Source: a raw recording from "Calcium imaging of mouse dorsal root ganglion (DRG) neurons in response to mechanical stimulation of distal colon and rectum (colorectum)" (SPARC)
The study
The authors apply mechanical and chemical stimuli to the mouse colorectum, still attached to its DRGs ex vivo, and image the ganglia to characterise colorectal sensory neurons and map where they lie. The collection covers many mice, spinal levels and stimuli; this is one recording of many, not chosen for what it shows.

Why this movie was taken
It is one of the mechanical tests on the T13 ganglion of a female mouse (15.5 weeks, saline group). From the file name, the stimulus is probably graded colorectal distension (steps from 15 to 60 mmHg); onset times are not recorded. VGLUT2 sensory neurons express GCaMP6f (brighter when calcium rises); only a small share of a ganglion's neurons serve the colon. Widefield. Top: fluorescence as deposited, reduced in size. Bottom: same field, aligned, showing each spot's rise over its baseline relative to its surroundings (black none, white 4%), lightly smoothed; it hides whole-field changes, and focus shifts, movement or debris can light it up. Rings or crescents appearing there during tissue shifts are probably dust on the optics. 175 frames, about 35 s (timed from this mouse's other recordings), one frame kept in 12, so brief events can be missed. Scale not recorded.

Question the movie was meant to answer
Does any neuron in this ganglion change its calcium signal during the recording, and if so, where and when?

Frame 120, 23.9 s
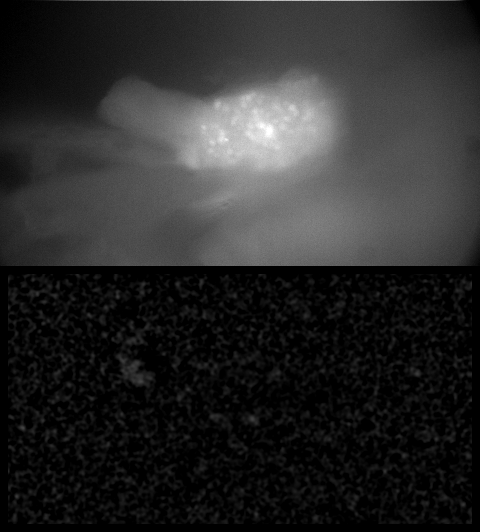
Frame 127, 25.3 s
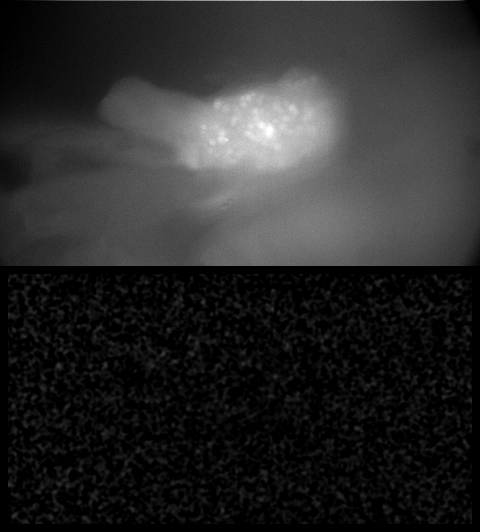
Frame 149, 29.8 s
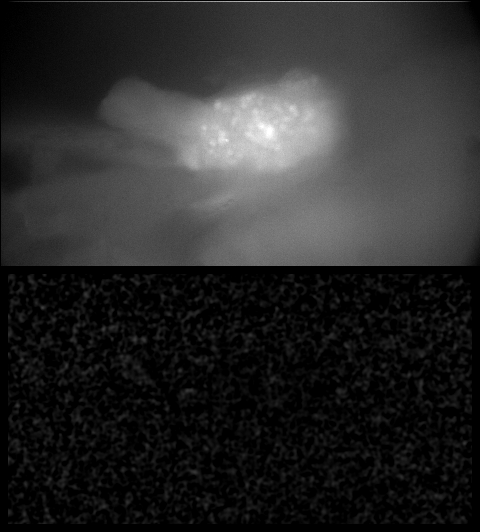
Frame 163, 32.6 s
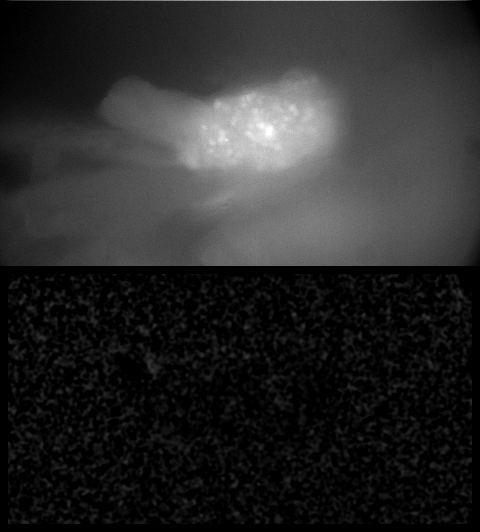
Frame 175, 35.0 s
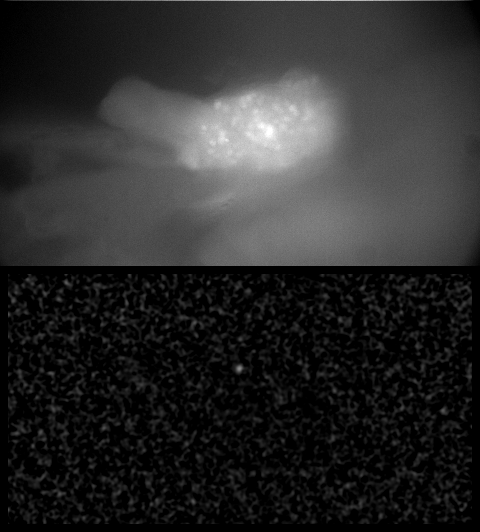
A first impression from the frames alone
Abrupt late calcium rise in a single upper neuron, cut off by the end of the recording. Seen: a compact, soma-sized signal of about 3% appears at 34.8 s and is still in place at 35.0 s. No neighbouring soma brightens. It is the largest somatic change in the movie, and per the notes the same site fires in other recordings of this ganglion. Established: a fast GCaMP6f onset fits a short spike burst invading the soma. Inference: if pressure rises in steps, a cell that joins only at the end could be a high-threshold afferent, but spontaneous firing fits equally well. Caution: the relative-change panel is visibly noisier in the first and last frames, as temporal smoothing with fewer neighbouring frames would produce. The 3% is therefore not strictly comparable with the 1-2% pulses, and the last two frames may not be independent.

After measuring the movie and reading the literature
Neuron's late flash followed apparent pressure release
One neuron in a mouse spinal ganglion really did light up at the end of the recording, but about 2.4 seconds after the bowel pressure was apparently released, and because the same spot also lit up in four of five other recordings, once even before any stimulus, it is probably a cell that fires now and then on its own.

What cannot be tested comes first: no pressure log, no skipped frames, no recording without stimulus and no proof that this neuron serves the colon. The cause of the flash is therefore not shown.

The flash itself is real. In the unsmoothed upper panel a spot about 7 pixels wide at (239,102) rises 3.0% in frame 174 and stays at 2.4% in frame 175, against noise of 0.31%, with flat surround, field and registration. It is the ganglion's strongest transient in this movie. The lower panel's smoothing leaks a trace into frame 173 and its last frame is noisier, but the event does not come from that processing. Keeping one frame in 12 limits timing and can hide brief events; it cannot create this one.

The same tissue spot fires in four of five other recordings of this ganglion. In lyr1_3 a whole event decays over several frames. The source paper gives single-spike transients above 3.5% lasting about 1.3 s, so this is plausibly one or a few spikes. A soma is inferred, since no outline is visible at rest.

The high-threshold idea does not fit. The tissue moves with the gut, and its position traces a four-step staircase with roughly 5-s levels in three of three distension movies, as the published protocol predicts. Here the last step apparently ends at frame 162, so the neuron fires about 2.4 s after release. None of five onsets in distension movies falls within the steps. Test events of 2% or more would almost always have been detected there, but 1.5% events only two times in three, so weak firing is not excluded.

Counting shear, none of eight onsets falls within the apparent stimulus, whereas other active sites have about 26 of 40 inside. This hints that the stimulus might pause the cell, but the evidence is thin. The test was post hoc, with about seven active sites to choose from. Distension alone gives P about 0.02 to 0.03, or 0.09 without one weak event. The end of shear is assumed; if it lasts to the end of the film, P is 0.07. One of three distension releases has no event, and a small bump in lyr3_2 at frames 26-27 coincides with the first step.

I therefore keep the ordinary reading: a sporadically active neuron, as another site in this ganglion also is, in six of six movies. The source paper reports evoked classes and does not mention spontaneous activity in the text read. Spontaneous DRG transients are known, and rare bladder afferents with ongoing firing inhibited by noxious stimuli have been mentioned. A colorectal counterpart remains a possibility for the full-rate data, not a result.

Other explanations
1) Spontaneous/ongoing firing, chance timing, possibly unrelated to gut: about 57%. For: fires before any step in lyr3_2 (2, 17, 21), under both stimuli, absent in lyr2_2; another site near (277,104) fires sporadically in 6 of 6 movies, in and out of windows (9 of 17 in window). Against: 0 of 8 onsets in windows. 2) Ongoing firing paused by stimulus and resuming, or an off-response: about 25%. For: 0 of 8, while other active sites had about 26 of 40 onsets in the windows, near chance (counting the two overlapping centres near (277,104) once); delays 2.4 s (main) and 1.8 s (lyr3_2). Against: no event after release in lyr2_2, so 2 of 3 distension releases; the 156 event is weak (1.5%) and fell below the all-site scan threshold; small in-window bump at frames 26-27 in lyr3_2 (1.2, 1.6%, on the decay of the frame-21 event, at first-step onset) and a one-frame 1.0% at 44. 3) Gut contraction or tissue recoil after release: about 8%; not testable. In lyr3_3 the event at 172 follows a tissue shift at 158-162. 4) High-threshold afferent recruited by top pressure: about 3%. Against: event after release; 0 of 5 onsets during steps; fires before steps and in shear movies. 5) Artefact: about 3%. Against: raw panel, flat surround, same tissue position in 5 of 6 movies, multi-frame decay in lyr1_3-S (3.6, 3.0, 2.4, 2.6, 1.2%); no negative-going false onset with the same detector in 6 of 6 movies. 6) Other, e.g. out-of-focus process: about 4%.

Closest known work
Nearest for the finding as kept: PMC11017743 (opened): spontaneous calcium transients in single DRG neurons in vivo (L4, GCaMP6s), 7.9% active in saline controls. Same: sporadic single-neuron transients; differs: lumbar, in vivo, no visceral stimulus, lidocaine control. What is left as new is only one further T13 example in a colon-attached preparation. Nearest for the modulated reading: PMC13254814 (opened): mouse bladder afferents, 'a fourth class of afferents that exhibits constitutive firing and is inhibited by noxious stimuli was occasionally observed', not pursued; differs: bladder, nerve recording. A colorectal T13 equivalent would be new but is not shown here. PMC7991386 (opened): same method, evoked responses only. PMC6513768 (opened), PMC6288476 (opened), PMC3791392 (opened): no distension-inhibited class or off-response in passages read.

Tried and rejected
Edge-smoothing artefact: rejected by raw trace. Motion/focus: rejected for frames 172-175. Running-median baseline with edge padding erased the final event; replaced by global or percentile baselines. Finding the end of shear by principal components: no clear step, and the method also missed the known distension steps in lyr2_2, so uninformative; shear end was varied instead. The first sensitivity test used only 2.5% events (658/660), which was too easy for the weak events counted; repeated at 1.5-2.5%. Other active sites as control: about 26 of 40 onsets in windows, so silence in windows is not forced by the analysis. In lyr3_2 the site near (277,104) has onsets at 17 and 155, close to 17 and 156 here; coincidence not tested. A different cell at (296,87) in lyr2_2 starts at 147, around the release drop at 149: one cell in one movie, not pursued. Searches for visceral off-responses gave only the bladder remark.

